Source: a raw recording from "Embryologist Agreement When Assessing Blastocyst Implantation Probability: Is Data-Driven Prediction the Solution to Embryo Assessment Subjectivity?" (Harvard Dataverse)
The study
Human IVF embryos were recorded in a time-lapse incubator. The deposit's spreadsheets show that embryologists and a model graded the videos for implantation probability, and that three embryologists gave Gardner scores. There are no treatment or control groups.

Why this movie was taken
It is one recording of the collection, not chosen for what it shows, so it may be uneventful. It films one living embryo in a round culture microwell (EmbryoScope-type, inferred); the large ring is the well wall. Grey is label-free transmitted light at one focal plane; there is no fluorescent marker. 481 frames, about 15 min apart (slightly uneven), run from 0.2 to 120.3 h on the instrument's clock; frame 100 = 25.0 h, 200 = 50.0 h, 300 = 75.1 h, 400 = 100.1 h. Clock zero is not stated (inferred: insemination). Insemination method, culture conditions, pixel size, grade and outcome are not given. No stimulus or treatment is recorded. Made from a compressed MP4, shrunk to 360 px, with one fixed contrast, corner labels blanked and no registration. Abrupt whole-field changes of position, focus or brightness are probably from the instrument or handling.
Question the movie can be used to ask: what visible changes does this embryo go through, and when?

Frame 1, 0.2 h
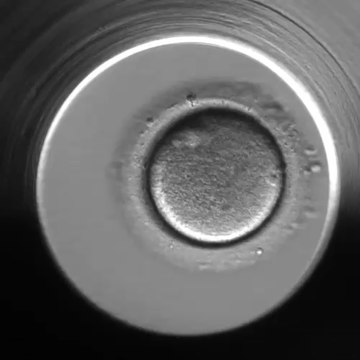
A single human egg, probably only just inseminated, fills almost all the space inside its zona pellucida, the glycoprotein coat that holds the early embryo together. Scattered remnants on and around the coat are probably leftover corona or cumulus cells and their matrix. So thorough a cleaning near time zero would fit sperm injection, but the method is not recorded.

In human eggs generally, sperm entry triggers calcium oscillations that release meiotic arrest. The egg then extrudes a second polar body and forms two pronuclei, which break down before the first mitosis at about a day. Maternal RNA and protein drive the first cleavages, with the main wave of embryonic genome activation around the 4- to 8-cell stage. Compaction follows, then a fluid-filled blastocyst with trophectoderm and inner cell mass. With no treatment applied, five days of recording test which of these steps this embryo completes, and when.

At present the cell is undivided, round and smooth-edged, with evenly granular cytoplasm. No pronuclei can be seen, as expected this early, so fertilisation is not yet shown. No polar body is clear in this focal plane. The paler cytoplasmic patch and the small irregularity at one edge cannot be identified; the latter might be an injection site or a fold of membrane.

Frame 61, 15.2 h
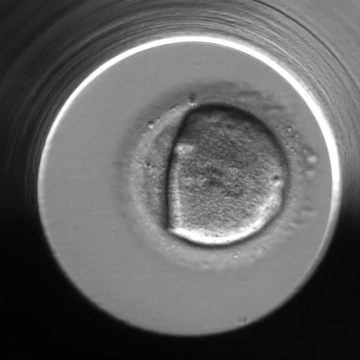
The egg has drawn back from one side of its zona, opening a crescent of perivitelline space while staying pressed against the coat elsewhere. It is still round at 5.2 h. Retraction is evident by 7.7 h, and the free face flattens until it meets the attached surface at sharp corners, changing less by 15.2 h. The zona keeps its shape, so the cell itself has moved or shrunk. Activated eggs generally release cortical granules, lose some volume and loosen from the zona. Uneven adhesion combined with cortical actomyosin tension could explain the straight face, but shrinkage in a stressed or unactivated egg could look similar.

The central cytoplasm becomes coarser from about 10 h, perhaps as organelles reorganise around forming pronuclei. Yet no pronuclear outline or polar body is clear, even at an age when pronuclei would usually be visible, so fertilisation remains unproven in this focal plane. The pale patch now lies just beneath the retracted membrane, and the irregularity opposite persists beside a shallow flattening. The cell has not divided.

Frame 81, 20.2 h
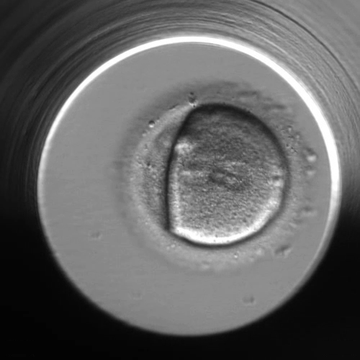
The cell stays in one piece and holds its shape, so any progress towards first mitosis is happening inside it. The straight free face and its sharp corners barely move from 15.2 to 20.2 h, which suggests the earlier retraction has settled into a stable balance between adhesion to the zona and cortical tension, rather than continuing shrinkage.

The central cytoplasm holds an elongated dark patch from the start of this interval, and it keeps its place for five hours while paler material gathers beside it. In human zygotes, microtubules from the sperm centrosome draw pronuclei and organelles towards the centre, so this could be a blurred pronuclear region. It lacks the smooth round outlines and nucleoli that would identify pronuclei, and clustered organelles in an unfertilised egg would look much the same. From about 16 h a faint rounded body lies in the crescent against the membrane, outside the pale patch; it might be a polar body out of focus, but it is not resolved. Fertilisation therefore remains unproven, and a well-timed cleavage would be the stronger evidence.

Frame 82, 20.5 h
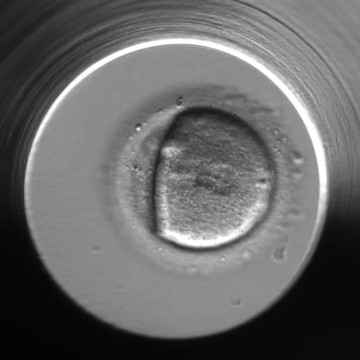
The egg does not visibly change in this quarter hour. It and its zona move together with the well wall, so the displacement is the dish being repositioned, not the cell migrating or turning. Relative to the coat, the straight free face, its two corners, the pale patch beneath it and the small irregularity opposite all keep their places. The cell therefore probably holds the same balance of cortical tension and zona contact, and that balance survives a small mechanical disturbance.

The elongated central patch remains, with its dark granular parts slightly rearranged, but no more than it has varied between earlier frames. It still shows no smooth pronuclear outline or nucleoli, so it neither supports nor rules out fertilisation. No furrow has begun. In normally fertilised human eggs, pronuclei usually break down a few hours after this age if clock zero is insemination, so an undivided cell is not yet late.

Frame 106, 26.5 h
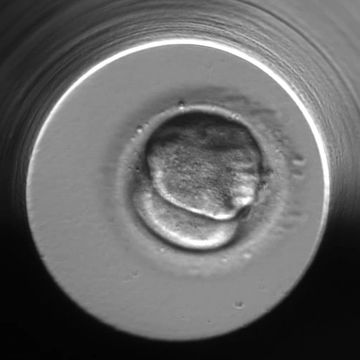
The egg completes its first cleavage between 24.5 and 25.5 h, after visibly preparing for it. From 21.5 h its sharp corners soften and the flat face bulges outward; by 23.5 h it is nearly round. Meanwhile the elongated central patch fades, leaving even granularity by about 22.5 to 23.5 h. This would fit pronuclear breakdown and mitotic rounding, in which the cortex tightens evenly and loosens from the zona, though no nuclei or spindle are visible. The re-rounding also shows that the flattened shape was reversible.

By 25.5 h two cells overlap, with a ruffled boundary and small blebs, probably membrane folded by the actomyosin ring and still being remodelled. By 26.5 h much of that boundary is smooth, but folds persist at one end. One cell looks larger, though overlap prevents a fair comparison.

Cleavage at this age makes successful fertilisation likely, if clock zero is insemination; parthenogenetic activation cannot be excluded.

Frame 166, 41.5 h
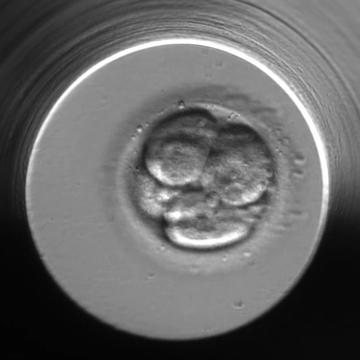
Both blastomeres go through their second cleavage, one shortly after the other. The one that had carried no folds shows a cleft at 35.2 h, and its sister divides at about 36.0 to 36.2 h. This is some 10 to 11 h after the first cleavage, a normal cycle length for human embryos and long enough for DNA replication. Four main cells result by 36.5 h, although overlap blurs some outlines. Maternal RNA and protein probably still drive this cycle.

Before dividing, the cells finish remodelling their cortex. The folded end of one forms a broad lobe at 28.5 to 29.0 h, which is smoothed away by 30.0 h; small blebs occupy that side by 31.5 h. The two cells then look smoother and closer in size, so overlap probably exaggerated their earlier inequality.

The new cells are angular at 36.5 h and rounder by 39.0 h, probably as cortical tension recovers after cytokinesis. Small bodies persist among them to 41.5 h; these are probably cytoplasmic fragments, though attached blebs are possible. No nuclei are clearly resolved. A second, well-timed cleavage strengthens the case for fertilisation without proving it.

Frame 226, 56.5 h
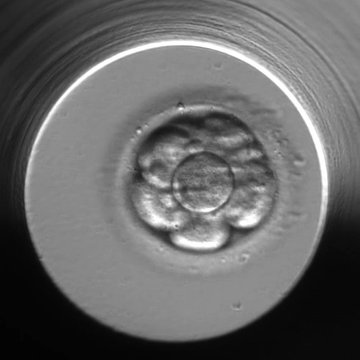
The embryo goes through a third, staggered round of cleavage between about 46.0 and 48.5 h, probably reaching about eight cells, then pauses. Little changes up to 44.0 h, which fits DNA replication in the four-cell cycle. Over the next two hours one blastomere rounds up and looks larger, as cells do on entering mitosis. A neighbour cleaves first, at 46.2 h, and another appears to divide near 47.5 h. The large round cell is still whole at 47.7 h but has gone by 48.0 h, with a smaller cell in the middle of the embryo. By 49.0 h smaller cells ring this round, granular blastomere, which lies in the focal plane. Its size roughly suits an eighth of the egg, but overlap prevents a count.

From 51.5 to 56.5 h the arrangement barely moves, so the cells are probably in interphase. In human embryos the main wave of genome activation falls around this stage, but nothing here reports transcription. The outer cells still bulge separately, so cortical tension still dominates over cadherin-based adhesion and compaction has not begun. A small body beside the central cell may be a fragment, though its origin cannot be traced.

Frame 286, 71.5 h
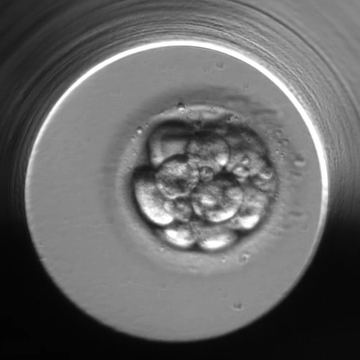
The embryo leaves its eight-cell pause and enters a fourth, staggered round of cleavage. The cells hold still to about 60 h. One outer cell then rounds up and protrudes as a separate lobe from 60.7 to 61.7 h, and smaller profiles stand in its place by 62.5 h, probably its daughters. An outer cell across the embryo gives way to two new profiles at 64.8 to 65.0 h, and another outer lobe has become two by 69.5 h.

The large central blastomere is a late divider. Its outline is partly hidden between 66.5 and 69.3 h, but it is sharp again from 69.7 h, elongates at 70.8 h and is replaced by smaller rounded cells by 71.0 to 71.3 h. At 71.5 h three round cells lie in that area, at about three-quarters of its diameter, close to what halving its volume would give; two are probably its daughters and the third comes from another cell. The embryo now probably has more than eight cells, but overlap prevents a count.

Human embryos that fail to activate their genome often arrest around four to eight cells, so continued cleavage suggests embryonic transcription is working, though nothing here measures it. Small bodies between cells are probably fragments. The cells remain rounded, with sharp boundaries, so adhesion has not yet flattened them together in compaction.

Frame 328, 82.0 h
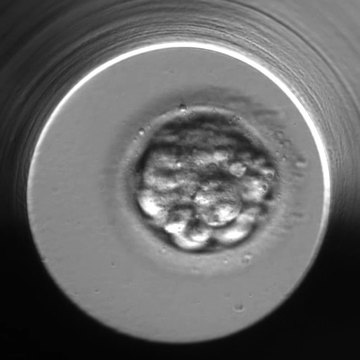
The embryo finishes a burst of division and then begins to compact, though unevenly, as its cells trade rounded free surfaces for shared contacts. Between 72.0 and 72.5 h a large outer lobe and the rounded cells beside it are abruptly replaced by smaller, reshaped profiles, so more of the fourth-round divisions probably occur here. The deep notch between two outer cells then shallows by 75.0 h, and from about 76 h the neighbouring part of the embryo has a smoother outer contour and few distinct cell borders. One round, granular blastomere stays sharply outlined from about 73 h to 75.5 h, then loses its edge by 76.0 h. In mammalian embryos, cortical actomyosin tension at the outer surface, with E-cadherin holding the contacts, pulls cells together this way. This start is close to the average of about 79 h reported for human embryos that compact fully (PMC9883889). Overlap and cells leaving focus could exaggerate the blurring.

The opposite side lags: its outer cells still bulge separately at 82.0 h, and a rounded cell is outlined again near the centre. Between 80.3 and 82.0 h, smaller lobes replace broader ones at that margin, so some cells are probably still dividing, and mitotic rounding may delay their flattening. A small body near the edge persists, apparently not incorporated, and is probably a fragment. No fluid cavity is visible.

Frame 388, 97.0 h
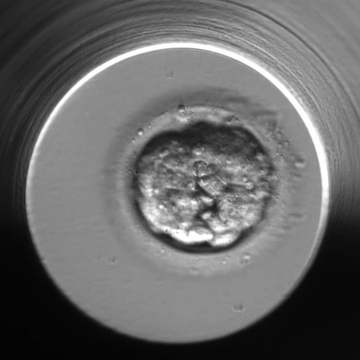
The embryo completes most of its compaction, briefly loosens, then tightens again. By 84.5 h the lagging cells have joined the smooth mass, and by 87.0 h few borders remain, so cell contacts now largely override each cell's tendency to round up. Small bodies stay outside along one flank to 89.5 h, probably excluded fragments or cells.

The loosening lasts little more than an hour. The margin is smooth at 91.3 h, breaks into rounded cells with deep clefts from 91.5 to 92.5 h, and is largely smooth again by 92.8 to 93.0 h. At 91.8 h one large rounded cell stands out, and at 92.0 h a smaller one with another body beside it takes its place, so mitotic rounding and division are the likelier cause, though temporarily weakened contacts are possible. Such episodes are common: about 60% of human morulae in one time-lapse series loosened and recompacted, and over a quarter of those did so with further division (PMC9883889). A small body is left outside the mass as it tightens.

Small dark gaps show between inner cells from about 93.3 h, and by 97.0 h a dark, branching cleft runs between them while the mass has drawn away from part of the zona. This might be where fluid begins to collect, as ion pumping draws water in behind sealed outer junctions, but gaps between reshaping cells are equally possible. A round body near the centre from 91.0 h may be a vacuole or trapped fragment. No smooth, expanding blastocoel is visible.

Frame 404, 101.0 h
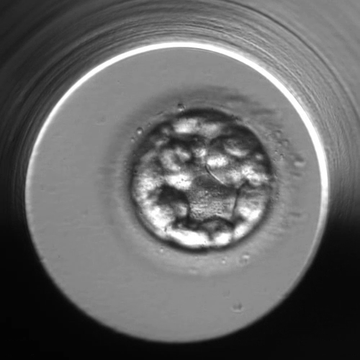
The embryo begins to cavitate, turning from a morula into an early blastocyst. The branching cleft of 97.0 h opens into several dark, angular gaps between rounded cells by 97.8 to 98.3 h. By 99.0 h a larger central space appears, and it widens through 101.0 h as bordering cells curve into it. This strengthens the fluid reading of the cleft and suggests that small pockets merge into one blastocoel. In mammalian embryos, outer cells pump sodium inward, water follows, and tight junctions hold it in; the pressure opens the weaker contacts.

The embryo also refills the retracted side of the zona, mostly by 99.0 h, so it has probably gained volume, though spreading could contribute. The zona is not clearly thinner yet.

The granular floor of the space is probably a cell layer seen through fluid. Cells remain thick on the far side of the cavity, but no inner cell mass can be identified. The round body seen earlier looks more like part of a cell at 97.8 to 98.3 h than a vacuole.

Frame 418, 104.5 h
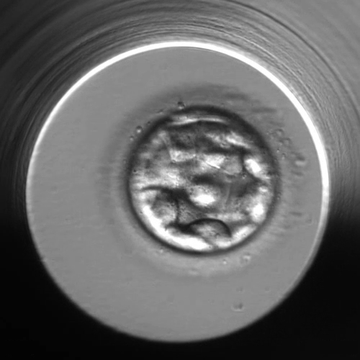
The early blastocyst expands as its outer cells stretch into a wall around accumulating fluid. Its diameter rises by roughly 5%, about 15% in volume if it is near spherical. Debris attached to the zona moves slightly outward, so the coat is probably beginning to stretch too.

The clustered rounded cells opposite the earlier cavity floor change fastest. By 102.3 h a thin, flat layer lines the zona there, and by 103.3 h most of their bulging outlines have gone, leaving broad angular areas and fine lines, probably borders of flattened cells seen face-on. This fits prospective trophectoderm spreading under fluid pressure while its junctions hold.

Flattening is uneven: two cells on the other flank stay domed into the cavity, with smooth, sharper outlines by 104.5 h. A granular mound brightens on the cavity floor from 102.8 h, perhaps a cell thickening, rounding or curving into focus, so the smaller-looking central space need not mean fluid loss. No inner cell mass can be assigned yet.

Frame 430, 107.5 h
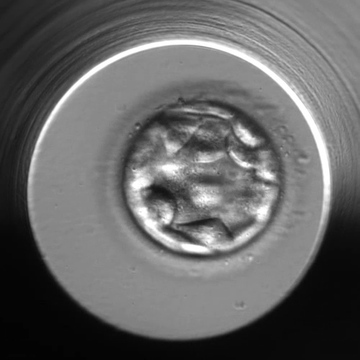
The blastocyst keeps expanding, perhaps a little faster: its diameter grows by about 7% in three hours, roughly 20% in volume if near spherical. Debris on the zona moves outward again, so the coat is probably stretching with it. Continued ion pumping, with water following behind intact tight junctions, would explain steady growth without a visible collapse.

A wall cell most likely divides within this expanding sheet. A broad curved cell edge at 105.5 h becomes a rounded dome at 105.8 h, a cleft crosses it at 106.0 h, and by 106.3 h two rounded cells lie side by side there, widening and flattening over the next hour. Rounding, cleavage and respreading within about an hour and a half suit mitosis better than shifting overlap, though no chromosomes are visible. The daughters stay along the wall, so they would add cells to the epithelium as it stretches.

Elsewhere the cells increasingly look pulled rather than rounded. One domed cell becomes a low, peaked shape with nearly straight sides by 107.0 to 107.5 h, as if neighbours were drawing it along the wall. The other still bulges into the cavity. The granular mound fades from 106.5 h, probably as that cell spreads or leaves focus. The rounded cells remain scattered, so no inner cell mass can yet be assigned.

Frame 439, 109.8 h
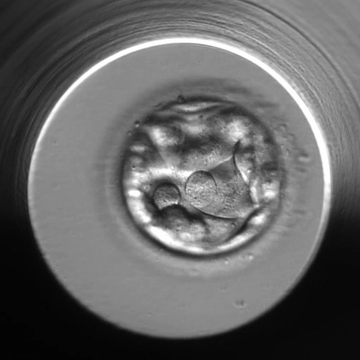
The blastocyst's wall keeps remodelling while its expansion nearly stops, its diameter changing by no more than about 1%. Fluid gain and leakage may be close to balance, or the stretched zona may be resisting; no collapse is seen.

From 108.8 h, granular cells on the cavity floor show sharp polygonal borders, supporting the earlier reading of a cell layer seen face-on, though a focus shift may help reveal them. One broad cell then narrows quickly: it is dome-shaped by 109.3 h and nearly circular by 109.8 h, while its neighbour's border advances into the vacated area. This fits mitotic rounding, with neighbours stretching to keep the epithelium sealed, but no chromosomes or daughter cells are visible, and extrusion is possible.

The persistent domed cell also rounds, leaving a smaller sphere above a dark, curved mass by 109.8 h. That could be a division or a cell being pushed out. Cells on the opposite flank are drawn into pointed, concave edges, probably by tension. No inner cell mass can yet be assigned.

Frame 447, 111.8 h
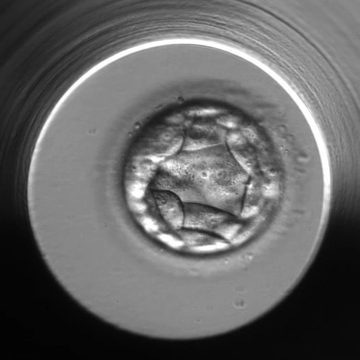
The blastocyst briefly contracts and then starts to refill. Between 110.0 and 110.3 h the outer diameter of its coat drops by about 2%, reaching nearly 3% below its 109.5 h peak by 110.5 h, and debris on one side of the zona jumps inward while the well floor stays still. Because the coat would thicken as it relaxed, the embryo itself probably lost around a tenth of its volume. The coat regains about half of the loss by 111.8 h. A sudden leak past a junction or a contraction of the wall, reversed by continued ion pumping, would explain the fast fall and slow recovery. This is far smaller than the loss of over half the volume used to define a clinical collapse (PMC6993169).

Around the same time the wall reintegrates both cells that had rounded up, so extrusion, which I had left open for each, now looks unlikely. The nearly circular cell on the cavity floor is still round at 110.0 h, but by 110.5 h it has spread flat and meets its neighbour along one fine border. No second daughter is visible, so either mitosis or a brief cortical contraction is possible.

The small sphere and the dark mass beneath it resolve by 110.5 h into two stacked, sharply bordered cells, plausibly sisters, lying beside a separate elongated cell. The upper one shrinks into a low wedge by 111.5 h and is then hard to separate from the wall, while the lower stretches. A tapered cell edge reaching the sphere from the opposite flank withdraws by 111.5 h, leaving taut, concave borders. No inner cell mass can be assigned.

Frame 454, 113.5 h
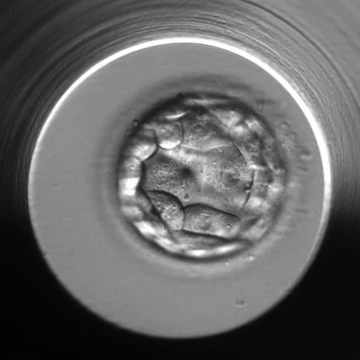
The blastocyst makes good its brief contraction by about 112.3 h and expands beyond its previous size, so its wall had not lost its ability to seal or pump. Its diameter rises by roughly 5 to 7% over the interval (about 15 to 20% in volume if near spherical). Debris on the zona moves outward again on some sides, so the coat is probably yielding as ion pumping refills the cavity. One straight border on the cavity's flank bows outward by 113.5 h, as rising pressure would cause.

On the opposite flank, a cell with a broad curved edge becomes a compact, sharply outlined sphere between 112.3 and 113.5 h. Mitotic rounding is plausible, but no division is seen. The lower of the two stacked, plausible sisters remains as a domed cell, sharing a fine border with the elongated cell beside it, which was already separate before the pair appeared. A faint oval in the elongated cell from about 113.3 h might be its nucleus.

A pale line and dark spot on the cavity floor could mark a cell junction or fold. No inner cell mass can yet be assigned.

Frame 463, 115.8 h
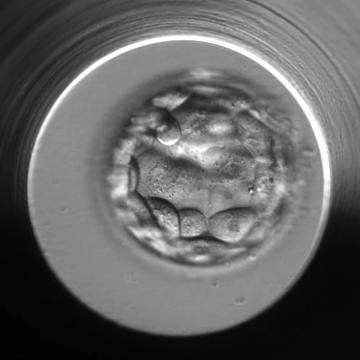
A cell in the blastocyst's wall divides, the clearest single division since cavitation. Still elongated at 113.8 h, it is two rounded cells with a narrow gap by 114.3 h. They touch again by 114.5 to 114.8 h, then broaden, the larger-looking one becoming pointed. Because the daughters lie side by side along the wall, the division adds epithelium without dropping a cell into the cavity. An oval granular area in the larger one by 115.8 h may be a re-forming nucleus.

The dividing cell is the elongated one beside the domed cell. It had its own outline before the apparent division next to it near 109.8 h, so neighbouring wall cells enter mitosis at different times, as expected once cleavage has lost its early near-synchrony.

Expansion continues, with diameter up roughly 7 to 10%, and a flank cell is thinned to a slim crescent, as fluid pressure would do. The opposite sphere stays round for over two hours, longer than a routine mitosis, so it may be a weakly spread or slowly dividing cell. No inner cell mass is identifiable.

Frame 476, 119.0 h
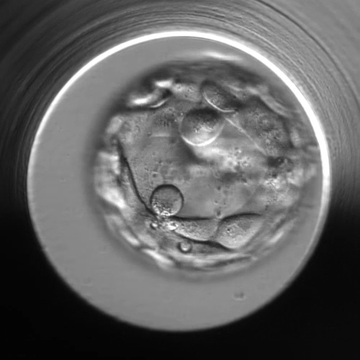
The blastocyst keeps expanding, its diameter up by roughly 8 to 10%, while one wall cell apparently breaks down. The domed cell beside the smaller new daughter is intact at 118.0 h, but is a blebbing cluster by 118.5 h. By 119.0 h a smooth sphere sits there in the cavity, with bright granules at its base and a small vesicle on the zona side. Apoptosis, with cortical contraction driving blebs, is plausible and known in human blastocysts; lysis or violent blebbing in mitosis remain possible. The adjacent daughter stretches from compact to low and wide, and a taut border forms on the other flank. With no collapse, neighbours have probably kept the epithelium sealed.

The long-lived sphere opposite spreads from 116.3 h, and by 118.0 h fine straight borders replace it, so it was reintegrated; no division is seen. A nearby cell rounds between 118.5 and 119.0 h, perhaps entering mitosis. The granular mound persists, but no inner cell mass can be assigned.

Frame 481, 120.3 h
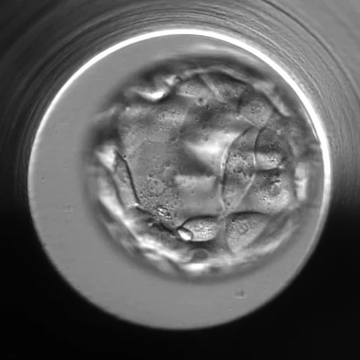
The blastocyst ends the recording expanded and still remodelling its wall, with dying and probably dividing cells side by side. The sphere at the breakdown site loses its sharp edge by 119.3 h and is gone by 119.5 h, leaving a bright bead beside the smaller daughter and granular remnants. Rupture of a terminal bleb or dead cell fits best, though loss of focus could contribute. This favours death over blebbing mitosis. The cavity does not collapse and diameter edges up by perhaps 2 to 4%, so the epithelium probably stays sealed.

The cell that rounded by 119.0 h spreads again by 119.5 h without visible daughters. On the nearby flank, an elongated cell at 119.5 h is replaced by two adjacent rounded cells at 119.8 h, probably sisters. They flatten by 120.3 h as long curved borders appear beside them. A ring-shaped structure in the larger earlier daughter is probably its nucleus.

The embryo thus reaches expanded blastocyst by day five, but no inner cell mass is identifiable and no hatching is seen.

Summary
Cleavage divides the egg without growth; adhesion and cortical tension then join its cells, and ion and water transport inflate them into a blastocyst (mechanisms known from other work). This egg drew back from one side of its zona by 7.7 h, re-rounded by 23.5 h and became two cells at about 25.0 h. The two blastomeres divided in turn at 35.2 and about 36.0 h. A third round ran from about 46.0 to 48.5 h and, after a pause, a fourth from about 61 to 72.5 h, giving probably eight and then more cells. Compaction began unevenly at about 76 h, was mostly complete by 87.0 h, loosened for about an hour from 91.5 h and was smooth again by 93.0 h. Small gaps between inner cells showed from 93.3 h, widened at 97 to 98 h, and a central cavity followed by 99.0 h. Expansion stalled at about 108 h, the blastocyst contracted slightly and suddenly at 110.0 to 110.5 h, and it then regained its size by 112.3 h; by 120.3 h its diameter had grown by roughly 40% or more. Meanwhile wall cells stretched, rounded and divided, and one probably died.

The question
The movie answers it largely. It clearly shows an undivided egg (0.2 h), first cleavage (furrow at 25.0 h), a multicellular embryo (41.5 h), a compacted mass with an internal cleft (97.0 h), a cavity (99.0 to 101.0 h) and an expanded blastocyst (111.8 and 120.3 h). The first two cleavages can be timed to the nearest frame or two; from the third round on, only some divisions can be timed, because overlapping cells prevent counts. Pronuclei and polar bodies were never resolved, although pronuclei show in other recordings of this collection, so fertilisation is inferred from development, and parthenogenetic activation is not formally excluded. No inner cell mass was identified, whereas three other recordings examined each show a compact clump; here it may lie out of focus or be small. No hatching was seen. Ages after insemination depend on an inferred clock zero, and implantation potential cannot be judged.

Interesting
First, the egg's straight free face disappeared before cleavage (21.5 to 23.5 h). The reversal is clear, and alternating rounder and distorted shapes are described in mouse zygotes and sporadically in human ones with abnormal pronuclear numbers (PMC8713988). Patchy zona adhesion yielding to mitotic cortical tension is a guess; imaging membrane, actin and chromosomes in donated research zygotes would test it.

Second, compaction loosened from 91.5 h and recovered by 93.0 h. This is common: about 60% of morulae did so in one series, over a quarter of them with further division (PMC9883889). Rounding of several cells for division is the likelier cause here, temporarily weakened adhesion the alternative; three-dimensional imaging of nuclei and E-cadherin would separate these.

Third, the blastocyst shrank abruptly at 110.0 to 110.5 h, by probably a tenth of its volume, and refilled within two hours, as two rounded wall cells were being reintegrated. The contraction is clear; whether those cells opened a leak is a guess. Later a wall cell broke down (118.5 to 119.5 h) without any such loss. Chromosome labelling, an apoptosis reporter and a tracer for junction leakage would test how neighbours keep the seal.

